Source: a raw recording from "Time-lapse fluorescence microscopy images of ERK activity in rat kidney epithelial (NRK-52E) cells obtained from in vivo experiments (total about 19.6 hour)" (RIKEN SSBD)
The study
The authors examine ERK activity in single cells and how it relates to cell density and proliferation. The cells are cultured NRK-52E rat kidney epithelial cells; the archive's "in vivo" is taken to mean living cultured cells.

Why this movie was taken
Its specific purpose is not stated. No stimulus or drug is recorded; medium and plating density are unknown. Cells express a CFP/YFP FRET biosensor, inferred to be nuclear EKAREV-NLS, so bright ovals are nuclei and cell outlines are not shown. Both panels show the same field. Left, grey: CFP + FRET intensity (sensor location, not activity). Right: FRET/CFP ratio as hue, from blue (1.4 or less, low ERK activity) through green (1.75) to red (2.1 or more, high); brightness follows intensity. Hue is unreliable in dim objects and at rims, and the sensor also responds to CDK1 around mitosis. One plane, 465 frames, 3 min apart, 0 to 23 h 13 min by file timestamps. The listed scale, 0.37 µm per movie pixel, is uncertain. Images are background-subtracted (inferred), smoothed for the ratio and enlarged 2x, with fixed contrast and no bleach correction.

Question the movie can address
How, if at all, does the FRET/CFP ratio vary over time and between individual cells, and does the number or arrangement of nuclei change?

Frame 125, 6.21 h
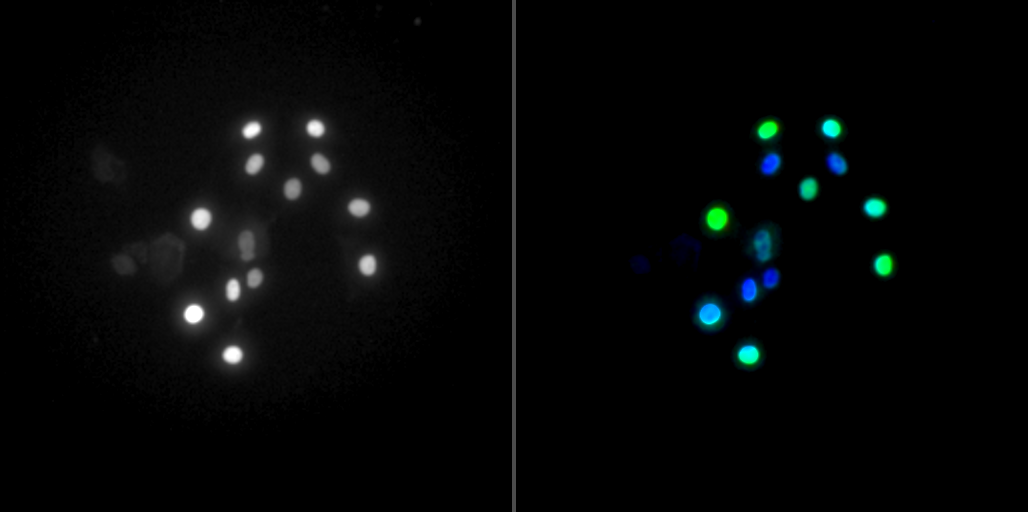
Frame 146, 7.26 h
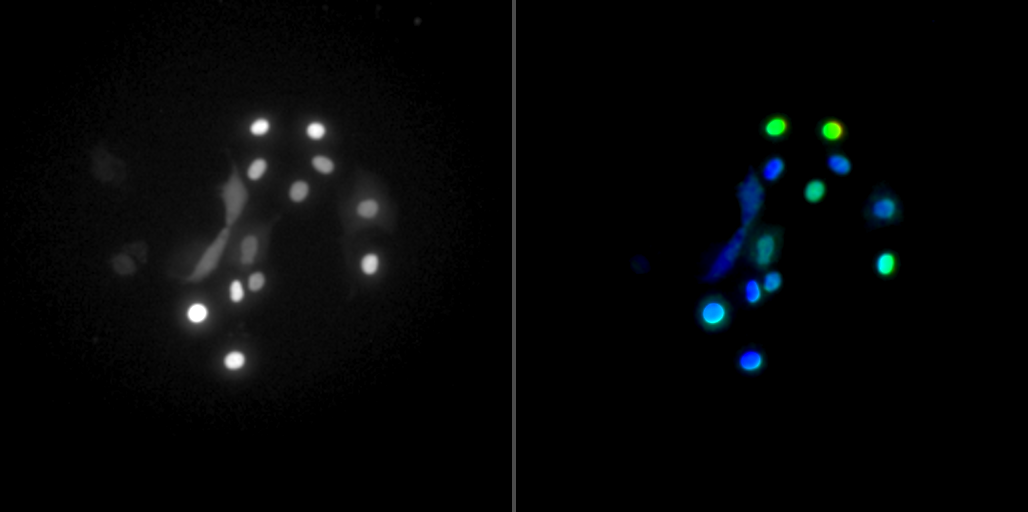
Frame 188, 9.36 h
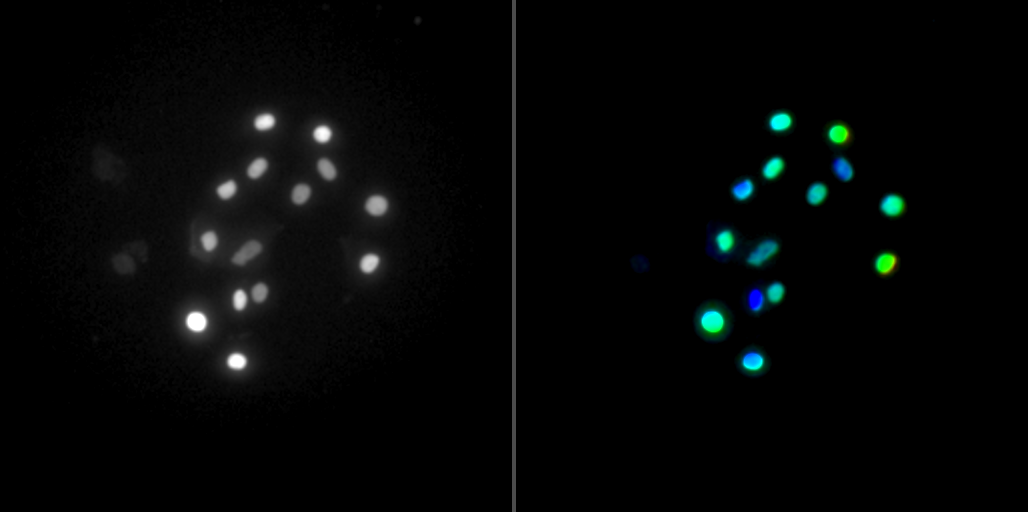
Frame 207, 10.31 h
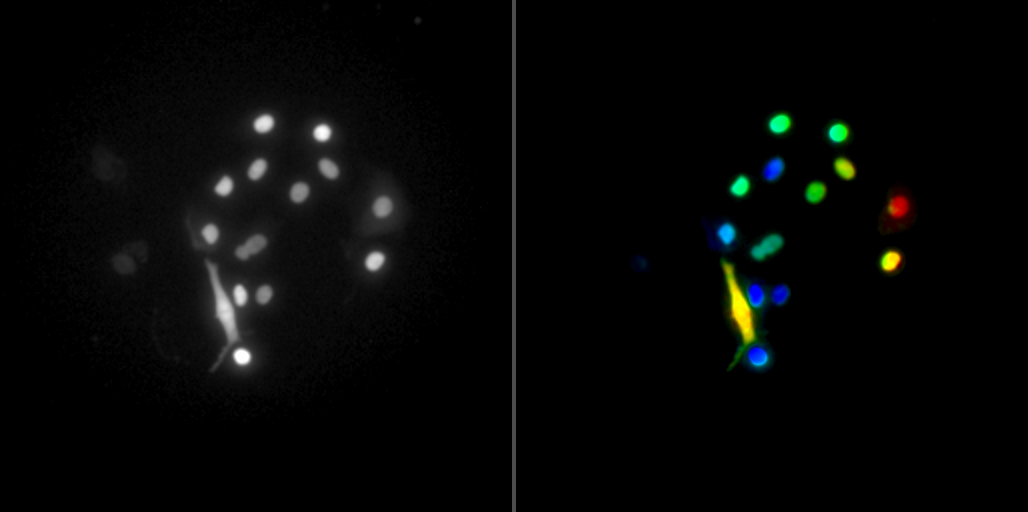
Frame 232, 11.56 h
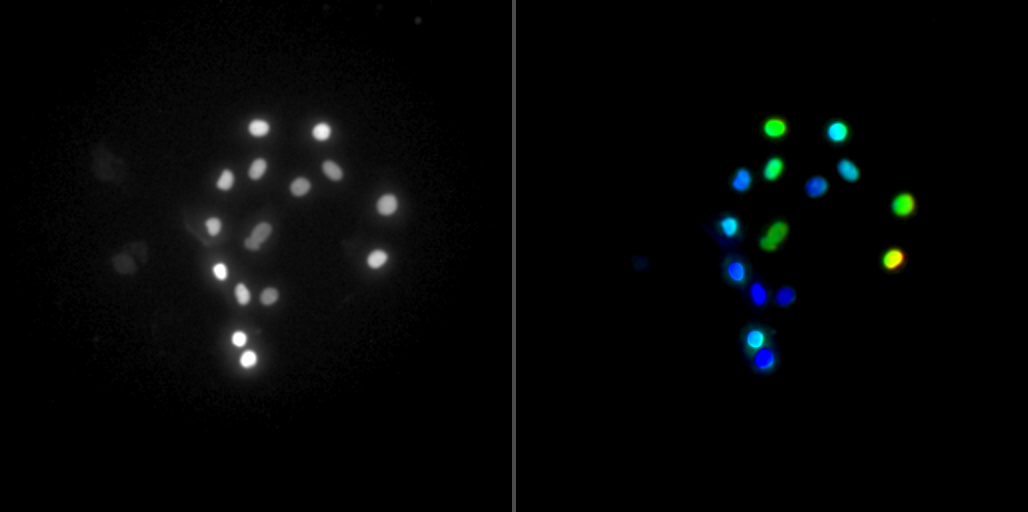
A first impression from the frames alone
Sensor spill is followed by a ratio dip and then an ERK-like rebound in nucleus and cytoplasm. Seen: the sensor fills the cell with a low-intermediate ratio at 9.91 h, then both nucleus and remaining cytoplasmic sensor read very high at 10.31 h as the nucleus refills, with no division. The notes report a fall after 13 of 15 measured leaks, usually with a rebound, but the lower-left daughter shows that the timing is not fixed. Inference: loss of the barrier may expose sensor to different phosphatases, and resealing or damage signalling may then activate ERK. ERK activation after nuclear envelope rupture would be notable if causal. Because the remaining cytoplasm is high too, altered nuclear access alone is a weaker explanation.

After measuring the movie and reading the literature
Nuclear leaks: a dip, then ordinary ERK pulses
When a nucleus briefly leaks its ERK sensor into the cell, the signal tends to dip over the next quarter hour and then rises again, but across the leaks counted the rise is no higher than the pulses these cells make anyway.

What cannot be tested here comes first: no dead sensor, envelope marker, inhibitor or second field is available. The second file is a crop of this field, 74 frames later, so it checks the measurement only.

The event is real. At frame 194 the right-edge nucleus loses its sensor without dividing; core brightness falls from 0.44 to 0.11 in two frames, and refill is half complete about 30 minutes later. The ratio stays near 1.77 for three frames, dips to 1.58, then reaches 2.06 with the cytoplasm rising too. In other leaks a bleb is visible just before, which suggests nuclear envelope rupture (inferred).

The same cell shows that the sequence is not fixed. Before three of its five leaks the ratio was already falling from a crest, and at frame 166 it rose straight through. It had reached 2.06 before any of these leaks, and unflagged neighbours pulse as high.

I compared 51 automatic events in six tracks with shifted and matched onsets. The post-leak peak was above the cell's own median in 28 of 50, and its mean was ordinary (1.796 against 1.787, p 0.37). In 13 events picked by eye as clear, without the bilobed nucleus that supplied 24 events, it was 1.869 against 1.835 (p 0.30). Injected rebounds of 0.15 were found in 27 to 30 of 30 runs; rebounds of 0.10 mostly were not without the bilobed nucleus. A general large activation is therefore unlikely; a small or cell-specific one remains possible, and the trough-matched peak is borderline (p 0.059).

The dip fares better. The ratio was lower five frames later in 10 of 13 clear events (mean fall 0.089, p 0.025) and in all 7 severe ones (0.162, p 0.007), though I chose the severe set afterwards. Matched controls also show excess (p 0.039 without the bilobed nucleus), and the trough-to-peak swing is larger (p 0.013 in clear events; p 0.0003 in 16 first-of-burst events). Against this, leaks tend to follow a rise when all events are used (p 0.018) but not in clear ones (p 0.22), so pulse timing may explain part. The ratio step at onset is slightly upward, which argues against simple dimming, although smoothing, clipping and shared raw data remain limits.

Rupture with recovery is published (PMC4962089), and spontaneous pulses are attributed to Aoki 2013, which I could not read. What may be new is the dip. Its cause is untested and it rests on one field.

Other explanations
1. Leak or resealing activates ERK: about 10%. For: frame-194 pulse, larger swing, borderline trough-matched peak. Against: no significant peak excess over all events; same cell reached 2.06 before these leaks.
2. Opening the nucleus lowers sensor phosphorylation (phosphatase access or lost nuclear ERK), without later activation: about 35%, compatible with ordinary pulses afterwards. For: 7/7 severe leaks fall, matched excess. Against: 3 of 13 clear leaks do not fall; at 194 the ratio stays 1.76-1.79 for three frames; 3 of the right-edge falls began before the leak; severe set post hoc.
3. An ERK crest, or its mechanical effect, favours leakage, so a fall follows naturally: about 20%. For: rise before leak (51 events p 0.018), crest phase p 0.029. Against: rise p 0.062 without track 17 and p 0.22 in 13 clear events; phase p 0.26 without track 17.
4. Dimming, background subtraction, smoothing, channel offset or focus: about 5% for frame 194, about 15% as a contributor to average dips. Against: ratio step at onset is +0.021 (no track 17 +0.019), opposite to the dip; sample1 agrees. It is the same raw data, so shared processing is not excluded.
5. Mitosis or CDK1: no division of this cell in frames 126-213.

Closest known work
Nearest, PMC4962089 (opened, passages): spontaneous repeated nuclear ruptures in lamin A/C-deficient and parental lines, nuclear mCherry-NLS loss then refill, events aligned in time. Same: leak and recovery. Differs: no kinase readout in passages read.
PMC9573968 (opened, passages): spontaneous ERK pulses, and ERK waves followed by myosin II activation. No rupture in passages read.
PMC6220176 (opened, passages): ERK pulses initiated by protrusions. No nuclear leak in passages read.
PMC8657813 (search opening only): compression and repair in transient interphase ruptures.
Left as possibly new: a fall in ERK-sensor ratio after spontaneous leaks. No paper on this appeared in checks, a limited open-access search.

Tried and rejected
Sample1 as replicate: rejected, same field. Dilution as cause of the dip: no drop at onset. A mean rebound near 0.15 above ordinary: not found, with working positive controls; my first claim that 0.10 would be seen holds only with track 17. Phase locking: not significant without track 17. Caveats: hue clips at 1.4 and 2.1 (2 of 50 post-leak peaks at or above 2.08); about 10 of 27 non-17 automatic events are weak; track 17 overlaps its twin lobe; leaks in bursts are not independent; 13 clear and 7 severe events were chosen by me after seeing traces; uncorrected tests. Shifted onsets wrap around each trace.

